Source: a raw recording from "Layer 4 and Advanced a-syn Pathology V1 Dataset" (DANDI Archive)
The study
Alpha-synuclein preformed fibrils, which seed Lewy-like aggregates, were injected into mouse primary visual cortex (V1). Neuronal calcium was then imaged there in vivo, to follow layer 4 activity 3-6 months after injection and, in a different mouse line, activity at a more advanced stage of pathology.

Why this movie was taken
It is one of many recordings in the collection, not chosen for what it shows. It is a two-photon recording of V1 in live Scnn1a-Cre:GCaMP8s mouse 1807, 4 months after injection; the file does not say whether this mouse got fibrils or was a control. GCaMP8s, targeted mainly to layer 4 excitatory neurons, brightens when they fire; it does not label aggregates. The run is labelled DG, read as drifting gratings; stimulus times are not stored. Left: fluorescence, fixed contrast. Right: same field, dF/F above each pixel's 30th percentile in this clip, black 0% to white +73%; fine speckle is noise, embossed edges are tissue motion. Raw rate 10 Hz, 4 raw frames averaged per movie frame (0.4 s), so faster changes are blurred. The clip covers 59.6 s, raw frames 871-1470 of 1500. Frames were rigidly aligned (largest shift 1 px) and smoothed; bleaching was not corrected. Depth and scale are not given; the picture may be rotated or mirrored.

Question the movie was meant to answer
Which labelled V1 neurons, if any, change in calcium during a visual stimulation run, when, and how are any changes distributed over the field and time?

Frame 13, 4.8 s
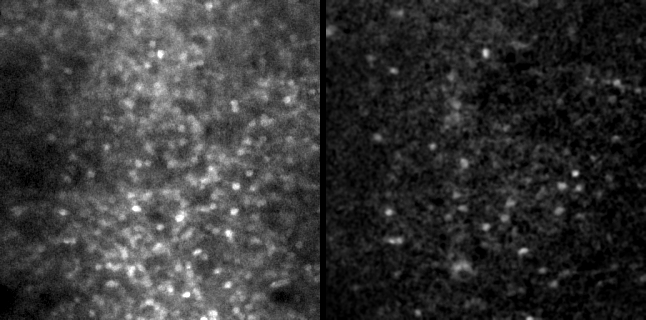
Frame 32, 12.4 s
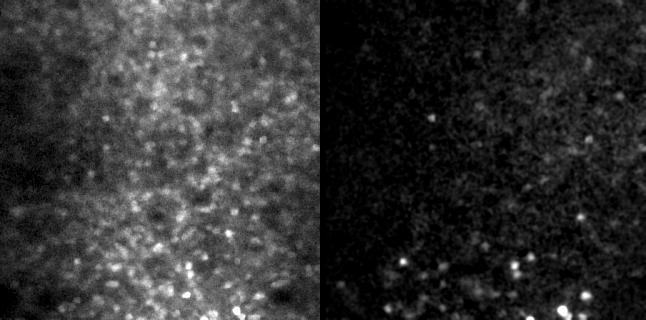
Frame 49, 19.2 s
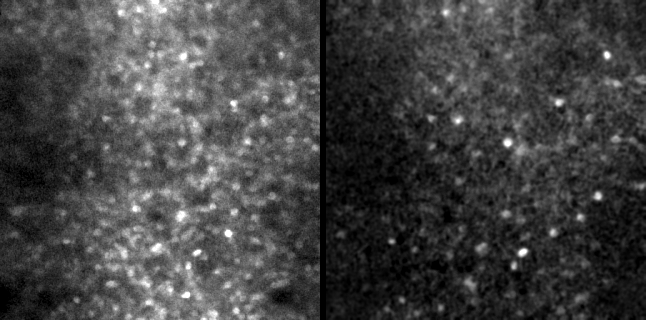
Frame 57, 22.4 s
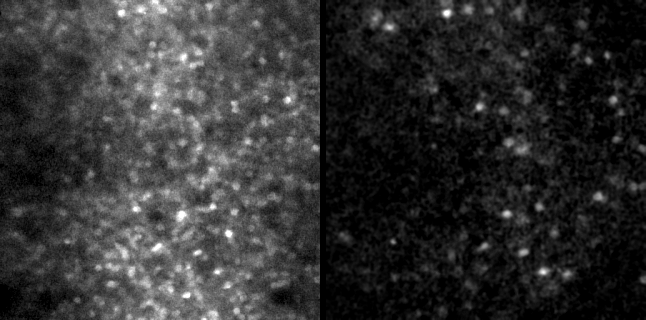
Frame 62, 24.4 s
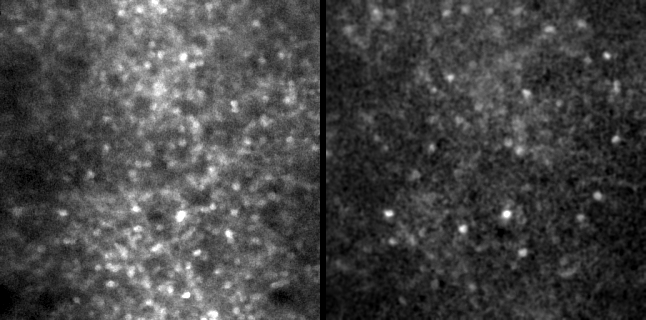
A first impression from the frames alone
Some neurons return about 24 s apart, six times the ~4 s rhythm, hinting at a hidden stimulus cycle. Seen: the upper-middle neuron switches on near 4.0, 28.0 and 52.0 s, each time close to a field-wide diffuse rise, and is quiet around 14-27 s and 40-51 s. The lower-left neuron stands out at 0-4.8 s and again around 23.6-28.8 s. The lower right-centre neuron is strong at 17.6-20.4 s and visible again at 43.2 s. The similar active sets near 36.8 and 59.6 s are also close to this lag. Inference: if the ~4 s rhythm is a grating cadence, a block of about six conditions would bring tuned cells back near 24 s, so cell recurrence could reveal the missing stimulus order. Against it: the upper-middle neuron also fires at 32 and 36 s without matching activity near 8-12 s, and a lower-middle cell active at 11-14 s is silent (dark) at 35.2 s. The lag was picked by eye after the fact, from few events.

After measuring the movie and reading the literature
Three neurons recur near 24 s; no cycle shown
In one minute of mouse visual-cortex imaging, three named neurons were active at times about 24 s apart, but one movie holds only two and a half such intervals, and across 300 candidate cell sites 24 s did not stand out reliably, so a hidden repeating stimulus order is not shown.

Layer 4 neurons tuned to one grating direction should light up each time that direction appears. If a run cycles through a fixed list, tuned cells return at the list's length. The first reader proposed about 24 s, six times a 4-s rhythm.

The tests that would settle this, the stimulus log and the full recording, are not available. The clip holds only 2.5 such intervals.

The described events are present in 3 of 3 named cells. In the dF/F panel the upper-middle neuron turns on at 4.0, 28.0 and 52.0 s. The lower-left cell is active at 2.4-5.2 and 23.2-29.2 s, and the lower right-centre cell at 18.0-23.2 and, more weakly, 43.2 s. I first dismissed the last cell, but its left-panel signal is clipped at white. All three also fire at other times. The upper-middle cell's 31.6-38.0 s period has nothing 24 s before it, although the cell is on 24 s after. None of the three repeats best at 24 s among 20, 24, 28 and 32 s.

Across 300 candidate sites, 4 cells had three onsets spaced by 24 s, against 1.4-1.7 expected (p 0.03 in the dF/F panel, 0.075 in the left). This favours the first reader, but it is uncorrected, includes the cell that raised the question, and drops to 1 of 263 once clipped sites are removed. More cells had 16-s triples. Same-cell onset pairs gave z 0.9, or 1.6 after removing the shared signal. Comparing 4-s epochs with neighbouring lags gave no excess (p 0.57; p 0.30-0.66 over phases and trace versions). Earlier permutation tests favoured 24 s here (p 0.02-0.05) and partly in another run of this mouse, but did not preserve slow drift.

None of four other grating movies shows a 24-s triple in 300 sites, nor a significant epoch contrast. The spontaneous movie comes closest (lowest p 0.06), though it should have no cycle.

The 4-s rhythm is real in this movie and is the top peak in 4 of 5 grating movies, but also, weakly, in the one spontaneous movie. That gratings drive it is inferred. Such a rhythm makes chance intervals fall on multiples of 4 s: an apparent 32-s excess faded after the shared signal was removed.

My reading is coincidence, about 80%. The negative is weak for sparse effects: planted tuning in 20% of sites gave z only 1.9 here. The cause of individual events is untested.

The record gives no stimulus order, and no source paper was found. The nearest opened paper, PMC7092962, already shows layer 4 cells responding to repeated gratings. A true cycle would add only an experimental setting.

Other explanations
1. Fixed block of about six 4-s conditions: about 7%. For: upper-middle onsets exactly 24.0 s apart, 2 other named cells, 4 of 300 cells (p 0.03 to 0.075), pairs z 1.6. Against: 1 of 263 unclipped sites (p 0.68), epoch contrast p 0.30-0.66, 0 of 4 other grating movies, 16 s gives more triples. 
2. Fixed cycle of another length, such as eight conditions (32 s): about 8%. For: 32-s contrast positive in 5 of 5 grating movies; main-movie onset pairs z 2.3-2.9. Against: significant in 0 of 5 singly (p 0.08-0.45), chosen after looking, main-movie z 0.9 after removing the shared signal. 
3. Image artefact generating the returns: about 5%. Against: upper-middle peak stays within 2 px over 7 checked frames, stated shift at most 1 px, no repeated frames. For: clipping at white in 37 of 300 sites affects amplitudes. 
Possible causes within the favoured coincidence account, not separated here: randomised grating order, arousal or movement, spontaneous firing. None can be tested, because neither stimulus times nor behaviour are available.

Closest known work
PMC7092962 (opened at passages), nearest: two-photon drifting-grating imaging through mouse V1 depth; nearly all layer 4 cells respond over repeats. Same: layer 4 and gratings. Different: 16 directions (8 in one run), 6.5 s stimulus with 13 s blank, about 0.8 Hz imaging, no fibrils, no recurrence lag. 
PMC9981605 (opened at passages): V1 orientations random or rotating in 30-degree steps, six orientations, at 4 per second. Same: a rotating order can bring back tuned responses. Different: speed, sensor, known order. 
PMC9481246 (opened, first 12,000 characters): behavioural state changes similarity between repeats; relevant to slow drift only. 
PMC8643497 (opened at passages): fibril-seeded mice, hyperreactive somatosensory layer 2/3; no gratings. 
PMC6971207 (not opened; abstract): layer 4 V1 with phase-reversing gratings. 
Left as new: nothing established; only an unrecorded stimulus order, if there is one.

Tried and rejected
Per-cell circular shuffles, the first reader's suggestion: each shifted cell keeps its own repeat interval, so they cannot test for one; at 24 s they gave z -7.4 without and +7.3 with high-pass filtering. Unrestricted block permutation: p 0.02-0.05 here, 0.00-0.19 in rec_16239337, replaced by permutation within three-epoch windows. Onset intervals with two ROI selections: 24 s z 1.0 and 0.3. A 40-s contrast was p 0.03 uncorrected, 0.25 family-wise. A 32-s cycle did not hold. ROI placement in a check snapped to neighbours and was corrected in a check. My first verdict on the lower right-centre cell was wrong because of display clipping, found in a check. A check finished only its named-cell part before an error. Field matching failed.

